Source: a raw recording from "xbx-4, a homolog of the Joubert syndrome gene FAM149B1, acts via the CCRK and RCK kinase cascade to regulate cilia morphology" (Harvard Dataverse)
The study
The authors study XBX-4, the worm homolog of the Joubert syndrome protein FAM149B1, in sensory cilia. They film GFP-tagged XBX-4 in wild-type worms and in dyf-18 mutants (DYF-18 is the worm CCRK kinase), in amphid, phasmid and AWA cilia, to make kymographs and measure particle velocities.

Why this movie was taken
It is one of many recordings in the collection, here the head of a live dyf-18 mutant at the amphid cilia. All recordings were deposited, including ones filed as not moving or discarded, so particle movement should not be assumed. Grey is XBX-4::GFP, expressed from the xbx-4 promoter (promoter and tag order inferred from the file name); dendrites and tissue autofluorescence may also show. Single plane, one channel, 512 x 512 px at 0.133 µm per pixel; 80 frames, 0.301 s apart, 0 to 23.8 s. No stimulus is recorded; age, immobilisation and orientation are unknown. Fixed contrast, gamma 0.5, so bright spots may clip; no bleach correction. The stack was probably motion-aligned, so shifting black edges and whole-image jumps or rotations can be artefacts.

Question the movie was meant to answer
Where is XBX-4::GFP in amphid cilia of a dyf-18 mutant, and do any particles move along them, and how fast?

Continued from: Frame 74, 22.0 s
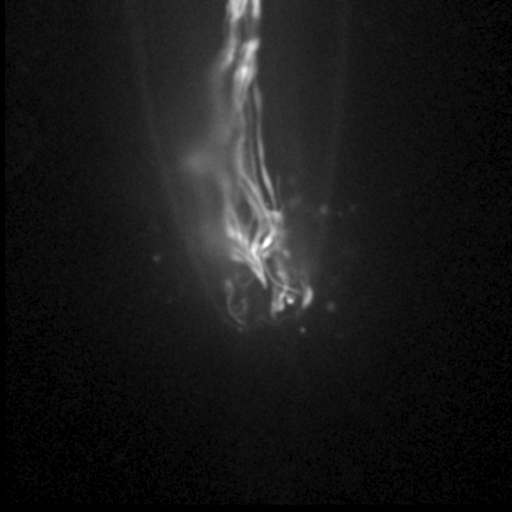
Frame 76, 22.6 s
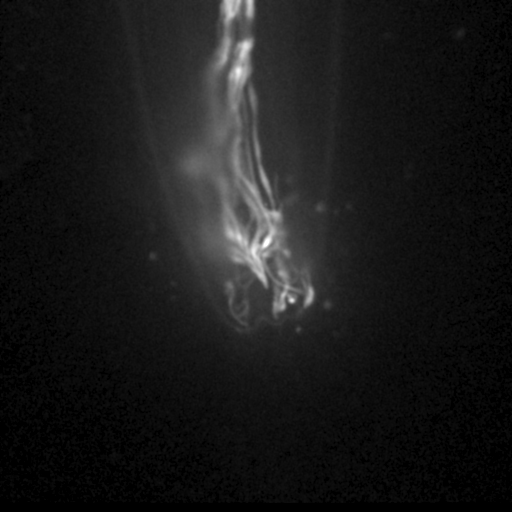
The nose keeps unbending and pushes slightly forward, with XBX-4::GFP still carried by its cells. Relative to nearly fixed specks outside the worm, the lips move about 0.8 µm, the amphid bundle tip roughly 0.6 to 0.7 µm and the presumed ciliary bases about 0.5 µm, spread over both frames, away from the hooked-ending lip and forward. The dendrites also advance by roughly 0.4 µm but lean the other way, so the pivot lies behind the bases, as at 19.0 s. Relaxing or opposing head muscle probably drives this.

The hooked ending's inner branch and the thread between the lips sharpen while the intense spot opposite stays bright and compact. The dimming at 22.0 s was therefore probably partly motion blur, not simply a reciprocal roll through focus.

The brightest base and the slender dendrite's varicosities keep their places, and no spot advances along the bundle. IFT would cover only 0.3 to 0.7 µm here, similar to the tissue motion, so this is weak evidence against transport.

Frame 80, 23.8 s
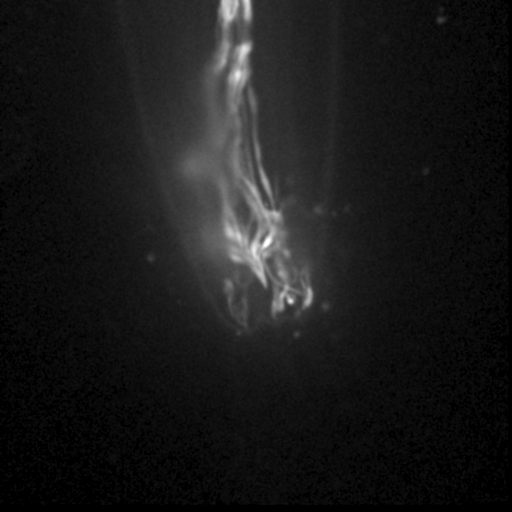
The nose finishes its forward swing, pauses, and then jerks back in the last frame, while XBX-4::GFP stays in its standing pool as the recording ends. Relative to nearly fixed specks outside the worm, the lips, amphid bundle and presumed ciliary bases advance until 23.2 s, hold still at 23.5 s and slip back about 0.3 to 0.5 µm by 23.8 s, probably as the muscle behind the push relaxes. The recording therefore stops during a movement, not at rest. The hooked ending's inner branch and the thread between the lips keep their form until 23.5 s and change only with that last jerk, while the intense spot opposite stays compact. This suggests tilt or motion blur rather than XBX-4 loss.

IFT at wild-type speeds would cover about 0.9 to 1.4 µm here, yet no spot leaves the brightest base or advances along the bundle. Over the whole movie, XBX-4 occupies dendrites, bases and probably cilia without DYF-18, but no particle can be followed, so no velocity can be given. Dim or crowded cargo remains possible, and this movie alone cannot attribute the result to losing DYF-18.

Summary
Amphid neurons send dendrites to the nose, where cilia sample the environment. In wild type, IFT motors carry cargo along these cilia. In this dyf-18 mutant, XBX-4::GFP fills the dendrites, the brighter swellings that are probably ciliary bases, and a tapered bundle, plausibly the cilia, about 5 µm long. Finer endings in the lips are also labelled. This distribution lasts from 0 to 23.8 s with only modest fading, probably bleaching or focus, so most of the visible protein behaves as a standing pool.

What changes is the tissue. The nose rests and then bends in bouts that begin about every 4 s, near 1, 5, 9, 13, 17 and 21.4 s. The first two bends swing the lips about 1 to 2 µm and are released within 2 s. The third is extended by a fast jerk at 11.1 s, leaves the lips almost 3 µm to the side until about 13 s, and is undone in steps by 19.6 s. The last bout bends the head the first way again, and the movie ends as the nose slips back. Head muscle or the pharynx probably drives this. The lips move most. Lip endings blur or fade, as at 11.1 s, then recover within a frame or two, which fits motion blur or tilt rather than lost protein. No labelled spot was seen advancing along the bundle.

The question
The movie answers this partly. Location is fairly clear: XBX-4::GFP lies in dendrites, presumed ciliary bases and a probable ciliary bundle, from 0.0 to 23.8 s. The swellings sit about 10 to 14 µm behind the nose tip, close to the 9 to 13 µm known for wild-type channel-cilium transition zones (PMC3965213), which supports calling them bases. The bundle ends nearly 6 µm short of the nose tip, so distal cilia are out of focus or poorly labelled. Without a ciliary marker these assignments remain tentative.

For movement, no particle could be followed, so no velocity can be given. The best evidence is the rest periods (3.9–5.1, 7.2–8.7, 11.7–12.9, 15.1–16.9 and 19.6–21.4 s), when wild-type IFT at about 0.75 to 1.2 µm/s (PMC3112216) would have covered about 1 to 2 µm. Kymographs of the bundle in these periods show no convincing moving tracks, although simulated particles of about 5% of the local bundle signal, arriving every 2 s, would have stood out. Abundant, bright trains are therefore unlikely, but dimmer, rarer or tightly packed cargo may be hidden. In two companion wild-type recordings XBX-4::GFP also fills dendrites and shows at most faint streaks, so neither the dendritic pool nor the lack of clear particles can be credited to losing DYF-18.

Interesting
1. The lips contain hooked and looped XBX-4::GFP endings and one intense spot. Inner labial cilia have sharply curved tips in wild type (PMC3965213), so some hooks may be theirs; others could be cephalic or misplaced amphid cilia, and the spot a protein accumulation or a cilium seen end-on. The structures are clear, their identity is not. Z-stacks with cell-specific and IFT markers, in mutant and wild type, would test this.

2. XBX-4::GFP is strong in dendrites, with stationary varicosities and one persistently brightest base. It may be soluble, overexpressed, or held back before ciliary entry. I am confident the pattern persists, but not of its cause. Photobleaching, an endogenous tag and a transition-zone marker would separate a mobile pool from a trapped one.

3. The head bends in bouts about 4 s apart, pivoting near or behind the bases. Specks on both sides of the worm shift together, so image alignment alone does not create the pivot, but this assumes the specks are fixed to the slide. A slow motor rhythm is possible; six bouts are too few to be sure. Longer recordings with muscle and pharynx imaging, with and without a muscle-paralysing drug, would test it.

